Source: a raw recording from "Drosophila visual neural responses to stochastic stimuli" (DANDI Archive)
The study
The authors image neurons of the motion-detection circuit in the optic lobe of living fruit flies viewing visual stimuli. They alter ion channel expression in single cell types to ask how the timing of excitatory and inhibitory inputs affects the speed tuning of the direction-selective T4 and T5 cells.

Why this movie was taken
It is one of many recordings made to measure the visual responses of individual cell types with and without manipulation; it was not chosen for what it shows and may be uneventful. The fly is female, with RNAi against the potassium channel slowpoke in Tm3, a medulla neuron that excites T4. Tm3 expresses GCaMP6f, which brightens as calcium rises. Two-photon imaging, 930 nm excitation, one fluorescence panel. The clip covers 0 to 59.69 s in 195 frames, each averaging 4 raw frames (about 0.31 s apart), so faster changes are blurred. Times assume 13 Hz; the series header says 3 Hz, taken to be an error. Stored frames appear already motion-corrected, which can leave black margins and jumps; no bleaching correction; 1 px smoothing; fixed contrast, gamma 0.9; enlarged 2x. Scale and orientation are unknown. The stimulus during this clip is not stored; horizontal stripes or uniform flicker are probably stray stimulus light.

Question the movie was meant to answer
Does calcium in Tm3 neurons with slowpoke RNAi change during a visual stimulus session and, if so, where and with what time course?

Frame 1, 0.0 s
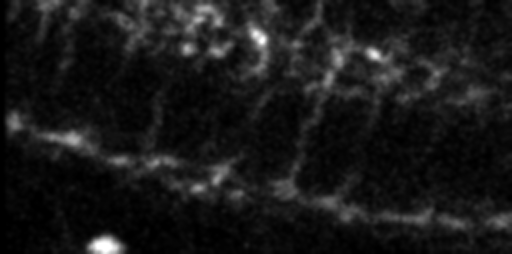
Tm3 neurons relay brightness increments (ON signals) through the fly's medulla. Each sends one process across the layers, with arbors at several depths, and continues to the lobula. In earlier work, the lamina neuron L1 drives Tm3, which is depolarised by light increments and excites T4 dendrites in layer M10 through acetylcholine. T4 computes direction by comparing this excitation with differently timed inputs from neighbouring columns. Slowpoke is a calcium-activated potassium channel that helps repolarise membranes, so its knockdown might prolong or reshape Tm3's depolarisation and the calcium that follows. GCaMP6f reports that calcium, not voltage, and each frame averages about 0.3 s, so fine kinetics are lost.

Here the Tm3 population shows two arbor layers, one broad and tangled, the other a thin, beaded sheet, joined by faint neurites crossing the sparse neuropil between them. These are probably two medulla strata, but orientation is unknown, so I cannot say which is M10. Varicosities stand out within both layers, and a very bright compact body lies beyond the thin sheet, perhaps a soma or a thick process. Brightness mixes calcium with indicator amount and neurite thickness, so this single frame cannot show which terminals are active; it sets the reference for later changes.

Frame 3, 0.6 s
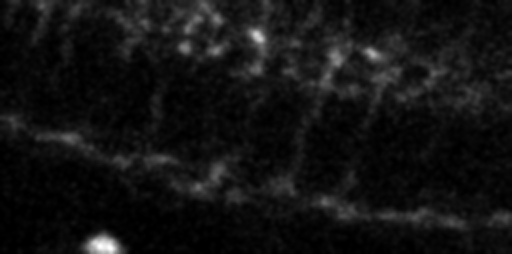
Calcium in the Tm3 arbors probably falls over this first half second. Both arbor layers dim together, the thin sheet by about a third, most of it in the first step, with its strongest varicosities fading most visibly. A fall shared by many neighbouring columns would fit Tm3 cells relaxing together from a depolarisation, as voltage-gated calcium channels close and pumps clear calcium. GCaMP6f decays over hundreds of milliseconds, so this speed is plausible. The trigger is probably a change in the stimulus, which is not stored; the clip begins well inside a longer session, so neither laser onset nor early indicator bleaching is a likely cause.

A small shift of the imaged plane could contribute, because one neurite crossing between the layers becomes clearer while others fade. The compact body beyond the sheet stays very bright, but it is saturated and so is a poor control. Without a control genotype, the decline says nothing about slowpoke loss.

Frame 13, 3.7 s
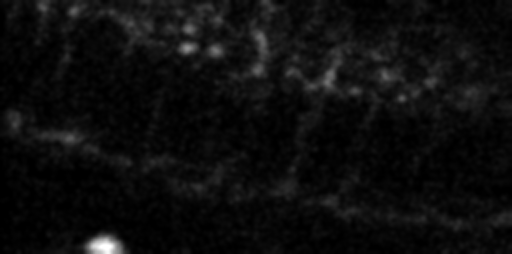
Tm3 calcium first recovers and then falls in two steps. The thin sheet regains about 40% by 0.9 s, peaks again at 1.8 s, drops at 2.5 s, partly recovers at 3.1 s and is faintest at 3.7 s, along its whole length. A shared loss like this would fit many columns losing ON drive together, with calcium extruded once voltage-gated entry slows. The recoveries on the way argue against simple bleaching and suggest that the drive itself fluctuates.

The broad layer falls with the sheet but unevenly. Between 3.1 and 3.7 s the compact varicosity loses more than half its signal and the upper curved neurite nearly half, while a neighbouring varicosity pair loses only about a tenth. Because these large structures keep their places and the tissue barely moves at this step, different calcium handling in different terminals or cells is more likely than other neurites entering the focal plane, although a small plane shift could still sharpen some of the beads.

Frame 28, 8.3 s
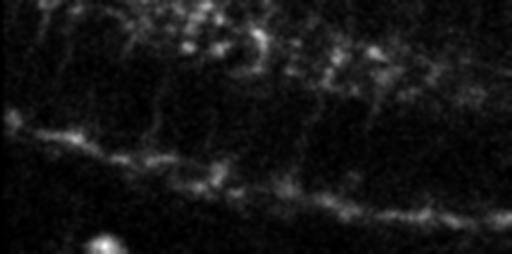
Tm3 calcium finishes falling within about a second, stays low for about 3 s, and then rebounds across many columns at once. The thin sheet is near its floor by 4.0 to 4.9 s and barely visible at 7.4 s; from 7.7 s it climbs, and by 8.3 s it is about four times brighter along its whole length, well above its 3.7 s level. The upper curved neurite and compact varicosity rise similarly, the varicosity pair much less. A shared light increment could do this by depolarising Tm3 cells together and opening voltage-gated calcium channels. A flat low phase ended by a sudden rise looks like drive switched off and on; slowpoke's part cannot be judged without controls.

The compact body follows more slowly: it keeps dimming by about half through the low phase, then turns upward with the sheet. A slow calcium signal in a soma could do this, since a large volume fills and clears slowly, but the body lies at the edge of the imaged field. The recovery argues against bleaching.

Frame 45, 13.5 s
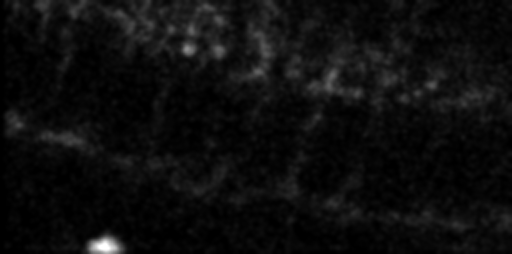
Tm3 calcium stays raised for about 4 s, fluctuating within that phase, and then falls across many columns in about a second. Both layers dip together at 8.9 and 10.5 s and peak at 12.3 s; between 12.3 and 13.5 s the sheet loses nearly two thirds of its signal along its length, while the upper curved neurite and compact varicosity fade with it. A shared loss of ON drive could do this: Tm3 repolarises, voltage-gated entry stops and pumps clear calcium, at a speed compatible with GCaMP6f. The two dips also occur, one frame later, in a second slowpoke-RNAi fly recorded over the same stretch of its session, so they are probably the cells following fluctuations in the stimulus and not tissue movement.

The varicosity pair and the compact body lose less by 13.5 s. This argues against a general loss of signal and suggests that calcium leaves some compartments more slowly. Repeated or fluctuating drive would explain the plateau; slowpoke loss could prolong it, but that is a guess without controls.

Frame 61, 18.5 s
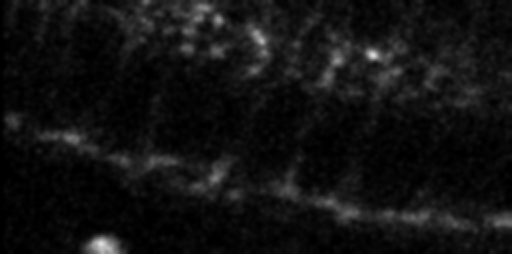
Tm3 calcium reaches its floor by about 14.5 s, stays low for nearly 3 s, then rises across many columns within about 1 s. The thin sheet is nearly lost from 14.5 to 17.2 s and recovers slightly by 17.5 s. At 18.5 s its whole length is bright, including a short side branch, at three to four times the low level.

In the broad layer, the upper curved neurite also brightens and the compact varicosity rises about fivefold. The long-lasting pair gains only about a third, so the terminals differ in how strongly calcium changes. Shared ON drive reopening calcium channels would fit. The compact body keeps dimming through the low phase, reaching half its 13.5 s level, and then rises with the terminals, which looks like a slower calcium change in a thicker compartment, perhaps a soma. The tissue sits slightly to one side during the low phase, so some plane shift is likely, but it is too small to produce changes this large.

Rises near 8 and 18 s, and falls near 4 and 13 s, hint at a repeating stimulus, but two cycles cannot establish that.

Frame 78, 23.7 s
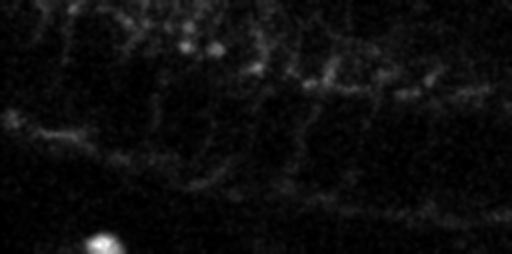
Tm3 calcium stays raised and fluctuating for about 4 s, then falls across most columns in well under a second. The thin sheet peaks at 18.8 s, dips at 20.0 and 21.5 s and is bright again between 22.5 and 23.1 s, so it does not simply drift down; by 23.7 s most of it is faint. The same dips occur one frame later in a second slowpoke-RNAi fly recorded over the same part of its session, which suggests that Tm3 is following changes in the stimulus.

The final fall is not simultaneous everywhere. The half of the sheet farther from the compact body dims about 0.3 s before the end beside it, which is still bright at 23.4 s. Neighbouring columns view neighbouring points in space, so a pattern crossing the visual field could do this. In the broad layer, the upper curved neurite and compact varicosity fade quickly, while the lower end of the curved neurite and the varicosity pair lag. Slower calcium clearance in those compartments, or cells with different drive, could explain that.

Falls near 3.7, 13.5 and 23.7 s, with rises between, support a cycle of roughly 10 s. Whether slowpoke loss sustains the plateau needs controls.

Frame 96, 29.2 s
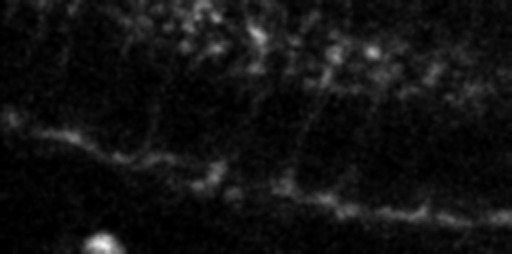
Tm3 calcium completes its fall within about 2 s, stays low until about 27.7 s, then rises across many columns. The thin sheet is already close to its floor by 24 s and at it by 25.5 s. It doubles by 28.0 to 28.3 s, dips once at 28.6 s and gains further by 29.2 s, reaching about three times the low level. The broad layer begins recovering at the same time, as expected if shared ON drive depolarises Tm3 and reopens voltage-gated calcium channels in both strata. The dip within the rise recurs, one frame later, in a second slowpoke-RNAi fly recorded over the same stretch, so the drive itself probably falters there.

Within the broad layer, the upper curved neurite and a compact varicosity gain most, while the lower curved neurite gains less and the long-lasting pair blurs late. This repeated selectivity points to terminals with different drive or calcium handling, with some plane shift.

Rises near 8, 18 and 28 s strengthen the case for a stimulus-locked cycle of about 10 s, and the full recovery of the signal argues against strong bleaching. Slowpoke's role remains untested.

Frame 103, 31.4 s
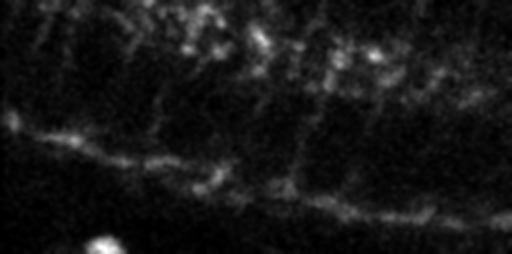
Tm3 calcium rises further through this interval while fluctuating strongly: both arbor layers end about a quarter brighter than they began, so the raised phase that started near 28 s is still building. Two dips, at 29.8 and 31.1 s, cut the thin sheet by 30 to 40% and weaken the upper curved neurite and compact varicosity with it, and each recovers within a frame. A second slowpoke-RNAi fly, recorded over the same stretch of its session, shows the same two dips one frame later. Tissue movement would not repeat between flies, so brief interruptions of shared ON drive are the better explanation, with GCaMP6f partly following them. The crossing shafts and varicosity pair dip less, as slower-changing compartments would.

At 30.8 s the half of the sheet nearer the compact body is still bright while the other half has already dimmed; the near half follows at 31.1 s. Because neighbouring columns view neighbouring points in space, a moving pattern could produce this order. A tilt of the tissue is possible but less likely. Whether slowpoke loss helps keep calcium raised remains untested.

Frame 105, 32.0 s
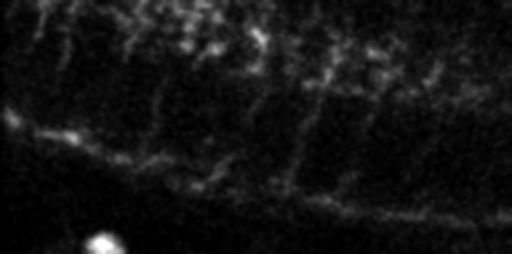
Tm3 calcium peaks at 31.7 s and dips again by 32.0 s, a third brief fall within the raised phase. The thin sheet fades by about 40% along the half farther from the compact body and about a quarter nearer it, and the brightest compact varicosity in the broad layer loses over a third of its signal. A falling shared drive could do this within GCaMP6f's decay time. The earlier fall in the far half repeats the order seen at 30.8 s and would fit a pattern moving across neighbouring columns.

Some Tm3 processes do not follow. Fine neurites leaving the broad layer stay sharp, the varicosity pair and lower curved neurite hold their brightness, and the compact body gains slightly. These may be compartments whose calcium changes more slowly, and a small plane shift could add to the mixture. The tissue moves very little between 31.7 and 32.0 s, however, so movement alone is a poor explanation for the dimming.

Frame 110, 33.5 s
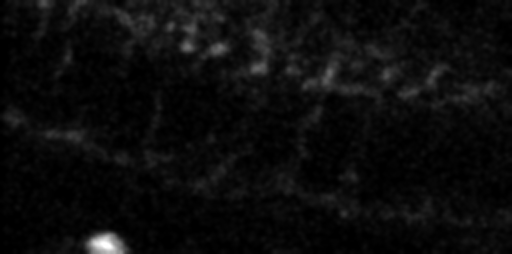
Tm3 calcium recovers by 32.9 s and then falls across many columns in about 0.6 s, probably ending the raised phase that began near 28 s. The recovery brightens the thin sheet, compact varicosity and crossing neurites together, so the 32.0 s dip was not the start of this fall. The sheet then fades in two steps along its length, while the upper curved neurite and compact varicosity lose most of their signal. Crossing neurites fade too, more than in the earlier dips, which favours lost ON drive, with less calcium entry and continued clearance.

As at 23.7 s, the lower curved neurite, the varicosity pair and beads along the edge facing the sheet lag behind. Calcium may leave these compartments more slowly, or they may be more weakly modulated.

This fourth fall at nearly 10 s spacing strengthens the case for a stimulus cycle. It must stay low to be confirmed as the end of the raised phase; slowpoke's contribution remains untested.

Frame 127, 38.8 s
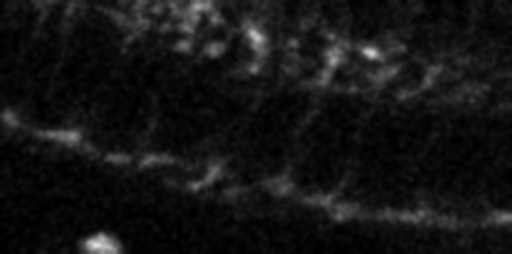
Tm3 calcium stays low for about 4 s, then rebounds across many columns by 38.8 s. The sustained low phase confirms the 33.5 s fall as more than a brief dip. The thin sheet is close to its floor from 33.8 s, apart from small upticks near 34.2 and 36.0 s, then begins to rise at 38.2 s and more than triples along its full length by 38.8 s, as expected if shared ON drive reopens voltage-gated calcium channels in both strata. The varicosity pair, lower curved neurite and inner-edge beads take about another second or two to settle, so clearance is slower there than in the sheet.

Recovery again favours the upper curved neurite and compact varicosity, which rises more than fivefold, while the varicosity pair gains about two thirds. The compact body declines steadily through the low phase to half its brightness and turns upward with the rebound. This looks like its own slow calcium change and suggests a larger, slowly clearing compartment such as a soma.

Rises near 8, 18, 28 and 38 s make a stimulus-locked 10 s cycle likely; slowpoke's role needs controls.

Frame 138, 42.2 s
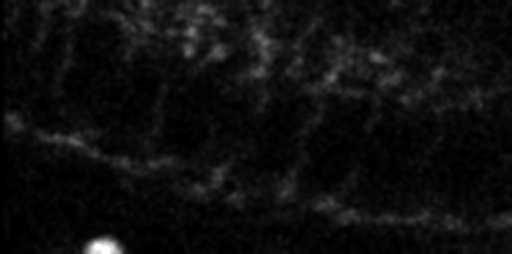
Tm3 calcium stays raised for nearly 3 s after the rebound, then drops across both arbor layers between 41.5 and 42.2 s. During the plateau the thin sheet and upper curved neurite hold most of their brightness, while the crossing neurites become clearer by 40.6 s. Calcium may build up later in these thin axon-like shafts than in the terminals, or the plane may have drifted onto them. A dip at 40.9 s recovers and leaves the crossing neurites sharp, so movement probably caused much of it.

The 42.2 s drop is broader: the sheet, upper curved neurite, compact varicosity and crossing neurites all dim, as expected if ON drive is lost and calcium is cleared. The compact body stays very bright, which argues against a general loss of signal. However, the fall comes about 1 s earlier than the 10 s cycle predicts, so it could still be another brief dip; only a sustained low phase would show that the plateau has ended. Slowpoke's contribution remains untested.

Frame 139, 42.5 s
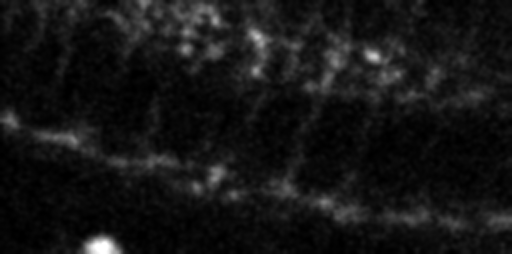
Tm3 calcium has probably not left its raised phase: within one frame the whole thin sheet nearly doubles, and the upper curved neurite and compact varicosity regain most of what they lost, so the 42.2 s drop was a brief dip and not the end of the plateau.

A renewed burst of ON drive could reopen calcium channels this quickly, and GCaMP6f can report it. A second slowpoke-RNAi fly, recorded over the same stretch of its session, dips and rebounds in the same way one frame later, which favours a change in the stimulus. The Tm3 processes do shift slightly together, and a bead and thin process along the broad layer's inner edge exchange brightness with a neighbouring segment, so a small plane change adds to the picture without explaining the recovery. The compact body stays very bright throughout, which fits a compartment too slow to follow such brief interruptions.

The early fall therefore does not count against the 10 s cycle, which still predicts a sustained decline near 43 to 44 s.

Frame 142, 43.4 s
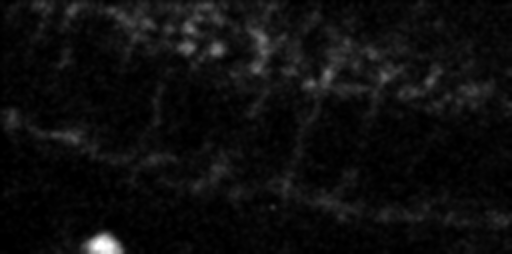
Tm3 calcium holds its plateau until 43.1 s, then drops across both arbor layers within about 0.3 s, when the 10 s cycle predicted a fall. The thin sheet fades along its whole length, the compact varicosity almost disappears and the upper curved neurite dims. Loss of shared ON drive would explain this: Tm3 repolarises, voltage-gated entry slows and calcium is cleared. GCaMP6f's decay makes so large a one-frame fall fast, so movement may steepen it.

The crossing neurites, clearest at 43.1 s, dim too, as at 33.5 s and unlike in most brief dips. The varicosity pair and beads at the broad layer's inner edge persist again, and a thin process beside those beads becomes clearer. Weakly modulated compartments could give the repeated pattern, but that process suggests a small plane shift as well.

Five falls now lie nearly 10 s apart, which strengthens the case for stimulus locking. Only a sustained low phase would separate this fall from another dip, and slowpoke's role remains untested.

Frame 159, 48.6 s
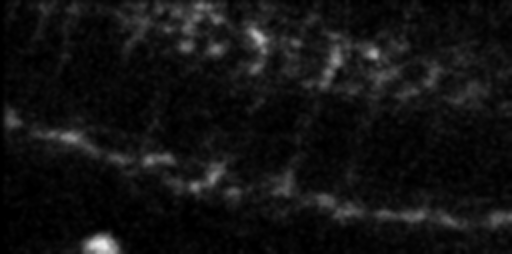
Tm3 calcium reaches its floor in the thin sheet almost at once, by 43.7 s, stays low until about 48.0 s, then rebounds across many columns by 48.6 s, which confirms the 43.4 s drop as the end of the raised phase. The varicosity pair and inner-edge beads take about another second to settle, so clearance is slower there. The sheet then triples along its whole length, as expected if shared ON drive reopens voltage-gated calcium channels.

The upper curved neurite and compact varicosity recover strongly again, and a short process beside them lights up farther along its length, while the varicosity pair gains about a third. The crossing neurites, though still faint, brighten by a similar factor to the broad layer, so calcium rises in these shafts at about the same time as in the terminals. The compact body keeps dimming through the low phase and rises modestly with the rebound, as a slowly changing soma might.

Five rises nearly 10 s apart, with high and low phases of about 5 s, suggest alternating stimulus and rest periods; slowpoke's role still needs controls.

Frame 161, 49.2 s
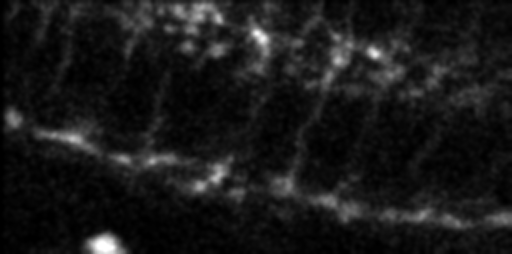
Tm3 calcium climbs well further into the raised phase. Within 0.6 s of the rebound the thin sheet gains nearly another half along its whole length, the upper curved neurite and the short process peak at 48.9 s and the compact varicosity keeps rising to 49.2 s. Continued ON drive, with calcium entry still outpacing clearance, would explain this.

The fine crossing neurites brighten with them, and by 49.2 s several can be followed, one continuously from the short broad-layer process to the thin sheet. Calcium entering along these shafts or spreading from the arbors could contribute. Movement is also likely to affect what can be traced: as the shafts appear, the short process resolves into finer branches and the lower curved neurite blurs. The compact body also gains about a quarter, continuing the slower rise expected of a larger compartment.

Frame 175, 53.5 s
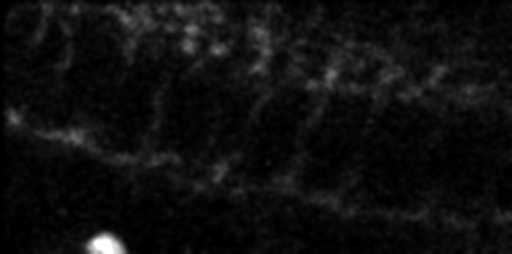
Tm3 calcium stays raised for about 4 s in two humps, sagging by about a third near 50.2 to 50.5 s and peaking again at 51.7 s, then falls across both arbor layers between 52.9 and 53.5 s. The compact varicosity weakens first, the half of the sheet farther from the compact body follows, and the end beside it is still bright at 53.2 s; by 53.5 s all have dimmed, as expected from lost ON drive, reduced calcium entry and continued clearance. The order along the sheet would fit a pattern crossing neighbouring columns. This sixth fall at nearly 10 s spacing strengthens the case for stimulus locking, though its low phase is not yet confirmed.

In other work, Tm3's voltage response is mainly transient, with a sustained part of about 10 to 20% of the peak (PMC5737883), so a single light step would not readily hold calcium up for 5 s. Repeated drive, such as a moving or flickering pattern, is more plausible; slowpoke loss might also prolong the response, but controls are needed.

The varicosity pair, lower curved neurite and inner-edge beads lag again, probably as slower or weakly modulated compartments. Crossing neurites sharpen and fade at different times during the plateau, so movement also affects their visibility.

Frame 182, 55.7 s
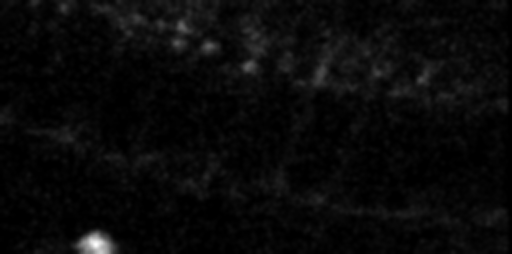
Tm3 calcium drains to its floor within about 1.3 s and does not rebound, so the 53.5 s drop was the end of the raised phase and not a brief dip. The thin sheet loses nearly half of its remaining signal by 54.8 s and is then flat at a trace. The crossing neurites nearly disappear too, as expected if ON drive is lost in many columns and pumps clear what entered. The tail is somewhat longer than GCaMP6f's usual decay, so a little residual drive or slow clearance is likely; slowpoke loss could contribute, but this needs controls.

The varicosity pair and the lower end of the curved neurite stay visible but also lose about a third and a sixth of their signal, so they are not unresponsive; they probably hold more indicator or resting calcium. The compact body dims by a third over the same interval, starting later than the arbors, as a slowly clearing soma might.

Movement still contributes: several beads and one crossing neurite blur at 54.8 s and partly return at 55.1 s, and the tissue then shifts sideways.

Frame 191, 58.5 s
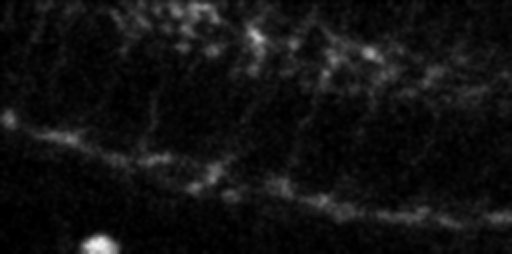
Tm3 calcium stays low until about 57.5 s, edges up by 57.8 s and then rebounds strongly across many columns by 58.5 s. This sixth rise, again about 10 s after the last, makes locking to a repeating stimulus the most likely explanation. The thin sheet brightens along its whole length while the broad layer recovers, as expected if shared ON drive depolarises Tm3 and reopens voltage-gated calcium channels in both strata. The upper curved neurite and compact varicosity gain most, while the varicosity pair and the neurite's lower end gain only about a quarter. That uneven gain argues against a general brightening of the image. The compact body turns upward as well, after dimming slowly through the low phase, as a large compartment receiving calcium from the same drive might.

Several crossing neurites become traceable with the terminals, so calcium probably rises in these shafts and the terminals together, with focus affecting which shafts are seen. Recovery this strong also argues against heavy cumulative bleaching in the sheet. Whether slowpoke loss alters these kinetics still needs controls.

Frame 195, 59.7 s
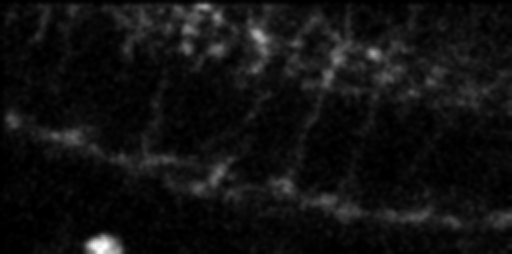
Tm3 calcium shows no lasting change over this last second, so the recording ends in the raised phase that began near 58 s. At 59.1 s the thin sheet, compact varicosity and upper curved neurite dim together by about 40%, then more than recover by 59.4 s. A second slowpoke-RNAi fly, recorded over the same stretch of its session, falters in its rise one frame later, so a brief pause in ON drive is likely, although the tissue also shifts.

By 59.7 s the sheet and compact varicosity dim by about 30% while the crossing neurites hold and sharpen, and one runs continuously from the short broad-layer process to the sheet. This could be another brief dip in faster-changing terminals, a plane shift, or both. The continuous shaft fits a single Tm3 axon linking arbors in two strata, as known for this cell.

Overall, Tm3 calcium rose and fell about every 10 s across many columns, in both strata but most strongly in particular terminals. Stimulus locking is very likely although the stimulus record is missing. Any slowpoke effect needs matched control flies.

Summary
Tm3 neurons carry light-increment (ON) signals through the medulla. In earlier work, L1 drives them and they excite T4. Depolarisation opens voltage-gated calcium channels, and GCaMP6f reports the calcium that enters.

Here, calcium in two Tm3 arbor layers rose and fell together about every 10 s. It dropped across many columns by about 3.7, 13.5, 23.7, 33.5, 43.4 and 53.5 s, and rebounded by about 8.3, 18.5, 28.3, 38.8, 48.6 and 58.5 s. In the thin sheet most of each fall took about 0.6 s, followed by a small tail of 1 to 2 s and a flat low phase of about 3 to 4 s. Each rise took about a second, and calcium then stayed raised for 4 to 5 s.

The sheet rose about fourfold along its whole length, as did the upper curved neurite and one compact varicosity; the varicosity pair, lower curved neurite and inner-edge beads rose less than twofold and fell later. The compact body followed with a lag of about 1 s and declined slowly through each low phase, as a soma might. Within the raised phases, brief shared dips, as at 8.9, 29.8, 31.1, 42.2 and 59.1 s, recur one frame later in a second fly of the same genotype, so they are probably stimulus-driven. The sheet recovered repeatedly, though the weakly modulated structures lost roughly a fifth to a quarter of their low-phase signal over the minute, perhaps by mild bleaching or drift.

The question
Largely answered. Tm3 calcium changes, with six falls and six rises at nearly 10 s spacing, in both layers. The clearest contrast is the thin sheet and compact varicosity, dim at 33.5 s and bright at 18.5 and 48.6 s. The final frame, 59.7 s, lies in the sixth raised phase.

Stimulus locking is very likely: a second slowpoke-RNAi fly recorded over the same stretch of its session repeats both the cycle and the individual dips with a one-frame offset. It is not proven, because the stimulus is not stored. The tissue also sits slightly to one side during the low phases, but this is too small to explain the changes. Kinetics below 0.3 s are unresolved, and the period depends on the assumed 13 Hz rate. A slowpoke-overexpressing fly shows a similar cycle, and a recording labelled as a genetic control a weaker one of about 9 to 10 s, so the cycle does not require slowpoke loss. Single flies with unknown stimuli cannot show whether the knockdown changes amplitude or kinetics.

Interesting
1. Tm3 calcium stays raised for seconds, although other work finds its voltage response mainly transient, with a sustained part of 10 to 20% of the peak (PMC5737883). The dips within each plateau suggest repeated drive, such as a moving or flickering pattern, although slowpoke loss may prolong depolarisation. I am sure of the plateau and fairly sure the drive fluctuates. Imaging control and knockdown flies during single light steps and moving gratings would separate these.

2. In every fall the half of the sheet farther from the compact body dims about 0.1 to 0.35 s before the end beside it, and some brief dips show the same order. A pattern crossing neighbouring columns could do this, or slower clearance at one end. Confidence is moderate, since the lag is about one frame. Faster imaging with motion in opposite directions would test it: a moving pattern should reverse the order.

3. The sheet, upper curved neurite and compact varicosity change quickly and strongly, while the curved neurite's lower end, the varicosity pair and the inner-edge beads change less and keep about 60% of their extra signal two frames into a fall, against about 20 to 26% elsewhere. Compartments or cells may differ in calcium entry, clearance or resting calcium. Confidence is moderate, because a recurring plane shift could add to this. A calcium-insensitive red marker, volumetric imaging and sparse labelling would decide.

